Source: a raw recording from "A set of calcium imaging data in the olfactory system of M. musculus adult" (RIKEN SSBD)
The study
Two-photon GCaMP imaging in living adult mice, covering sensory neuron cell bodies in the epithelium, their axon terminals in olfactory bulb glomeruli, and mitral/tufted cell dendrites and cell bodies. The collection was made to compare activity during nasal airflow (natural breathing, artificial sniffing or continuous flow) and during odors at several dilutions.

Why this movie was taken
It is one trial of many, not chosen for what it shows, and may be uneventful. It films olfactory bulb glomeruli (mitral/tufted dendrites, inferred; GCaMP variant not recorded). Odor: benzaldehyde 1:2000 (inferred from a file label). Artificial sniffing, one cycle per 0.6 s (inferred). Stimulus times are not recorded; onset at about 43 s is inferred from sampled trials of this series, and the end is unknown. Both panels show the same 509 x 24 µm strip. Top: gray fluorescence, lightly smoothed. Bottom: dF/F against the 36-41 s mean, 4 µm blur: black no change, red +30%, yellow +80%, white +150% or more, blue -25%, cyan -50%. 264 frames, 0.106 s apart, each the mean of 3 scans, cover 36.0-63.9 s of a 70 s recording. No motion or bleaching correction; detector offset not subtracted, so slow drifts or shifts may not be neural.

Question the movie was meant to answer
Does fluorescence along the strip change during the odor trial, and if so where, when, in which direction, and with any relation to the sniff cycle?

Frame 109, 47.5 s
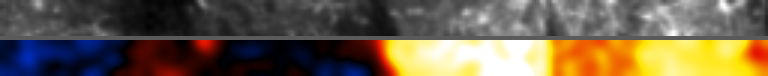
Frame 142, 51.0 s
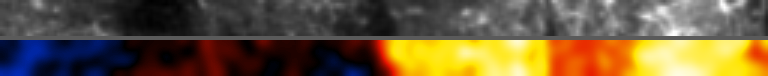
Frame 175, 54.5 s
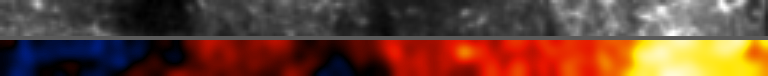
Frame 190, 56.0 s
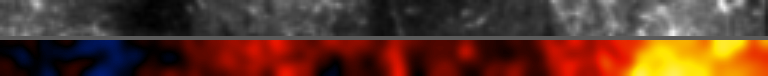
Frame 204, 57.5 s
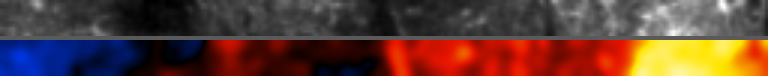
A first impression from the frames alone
Two strongly driven neighbouring glomeruli part ways during one odor: one fades over many sniffs, the other recovers and holds. Seen: both areas exceed about +130% near 44.7 s. From about 48.5 s the first glomerulus loses height with each sniff, to about +28% in the 54.5 s trough, while the far tufts, after an early sag, edge up again and stay at about +105-140% until about 55.6 s. The fade covers nearly the whole width of the first glomerulus. Known: receptor adaptation, presynaptic inhibition and facilitating or depressing input can differ between glomeruli. Inference: the ratio of the two outputs changes several-fold while the odor is probably constant, so the bulb's map of this odor is not stationary. A falling odor concentration with different receptor affinities could do the same: the more sensitive glomerulus would stay saturated.

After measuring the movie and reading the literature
Two odor-driven glomeruli part ways during one odor
In a single recording of one odor, one small relay station in a mouse's smell centre lost about four fifths of its signal over about ten seconds while another, about 66 micrometres away, stayed strong; the cause is untested.

What cannot be tested comes first: there is one odor trial, no repeat, no dilution series and no record of odor concentration. The claim is about one pair of areas in one movie.

In that movie two strongly driven areas of the olfactory bulb, about 66 um apart, start alike and end differently. Both reach about two thirds of their early maximum within the first sniff. The first glomerulus holds until about 48 s, then loses signal sniff by sniff, from a cycle mean of about 66 units to 14 by 54.9 s. The far tufts sag from 100 to 81, recover to 97 and are still at 90. The ratio falls from 0.78 to 0.16. The loss is alike in 8 of 8 bins of the first glomerulus and absent in 6 of 6 bins beyond px 635. Drift, clipping, repeated frames and averaging do not explain it. The patch between them also declines, so the area that holds is the unusual one.

The airflow movie is the only control. The first glomerulus ignores airflow. The far area responds and fades to about a quarter, so it can fade, yet did not under odor. An airflow-responsive area at the left end is flat in the odor trial, against a flow step as cause.

The mechanism stays open. A falling concentration with a more sensitive far receptor would give the sigmoid fade, the order of loss and the far area's 3 s tail. Against it, the first glomerulus's peak within each sniff moves earlier, from 71 to 127 ms ahead of far, in 7 of 7 bins. Dilution is reported to delay such responses, but so is adaptation (PMC4672005), so the advance fits neither simple account. A simple indicator model does not produce it (0 of 15 settings). Nor is it a general mark of fading: the patch advances by only 17 ms, and the two clearly fading areas in the airflow movie do not advance. Growing inhibition that trims each response is one possible reading, untested. I favour glomerulus-specific loss of drive (58%) over falling odor (32%).

The general phenomenon is known. PMC8059884 describes glomeruli in one field adapting, holding or facilitating to the same odor, with a pattern that changes during a presentation; PMC8474650 shows uneven adaptation of output with checked pulses. This is a longer, single-trial case. The likely source, Iwata et al. 2017, could not be read. Repeats at several dilutions with a photoionisation record would decide the cause.

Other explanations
1. Odor concentration falls and the more sensitive far glomerulus stays near its ceiling. About 32%. For: sigmoid fade; order of loss first then far; after the 55.6 s drop far holds 55-70 units for about 3 s while first is below 10. Against: peak advances instead of delaying; far rises no faster at onset, though this is weak because the first leads at every sniff by 60-80 ms.
2. Far response held up by airflow or mechanosensory drive. About 5%. For: far responds to airflow, first does not. Against: that response fades to about a quarter; px 0-115, also airflow-responsive, is flat in the odor trial.
3. Indicator saturation hides a fall in far. Under 5%. Against: sniff swings persist. As a source of the phase advance: a simple binding model with a fixed-time, fading input gave shifts of -1 to +30 ms in 15 of 15 settings, never the advance; the model is crude and the indicator is unknown.
4. Motion, focus, bleaching, clipping, averaging. Under 2%.

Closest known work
Nearest: PMC8059884 (opened). Glutamate input to mitral/tufted dendrites adapts, facilitates or holds by glomerulus and odor; its Fig 5E caption describes four glomeruli in one field, the most sensitive adapting more at high concentration while others facilitate; postsynaptic calcium patterns match (r = 0.87 anesthetized); relative pattern changes within a presentation. Same: divergence within one odor. Differs: 2-4 s odors and averaged trials; here about 11 s, one trial. Left as new: only the longer course and the phase advance.
PMC8474650 (opened): output adapts more than input, heterogeneously, across repeated 3 s odors with detector-checked pulses. Differs: between presentations.
PMC4585128 (opened): 30 s odor reduces later responses, attributed to the periphery. Differs: before/after test.
PMC4672005 (opened): dilution and adaptation both shrink and delay responses (medians a few ms). Differs: here the shrinking response comes earlier.
PMC3610170 (opened): decay with sniff number in awake mice.
PMC11908152 (opened): diverse concentration curves between glomeruli, benzaldehyde included.
PMC12236928 (opened): early glomeruli suppress late ones within a sniff.
PMC6666444 (Lecoq 2009): tried, not available.

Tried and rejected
Rejected: motion, repeated frames, clipping; exponential fade; airflow as cause of the sustained response; contamination and fade-induced phase error; simple indicator saturation as cause of the advance. Inconclusive: onset order as a test of receptor sensitivity. Not possible: repeats, dilutions, odor record, axon recordings. Two planned phase-shift searches were refused.

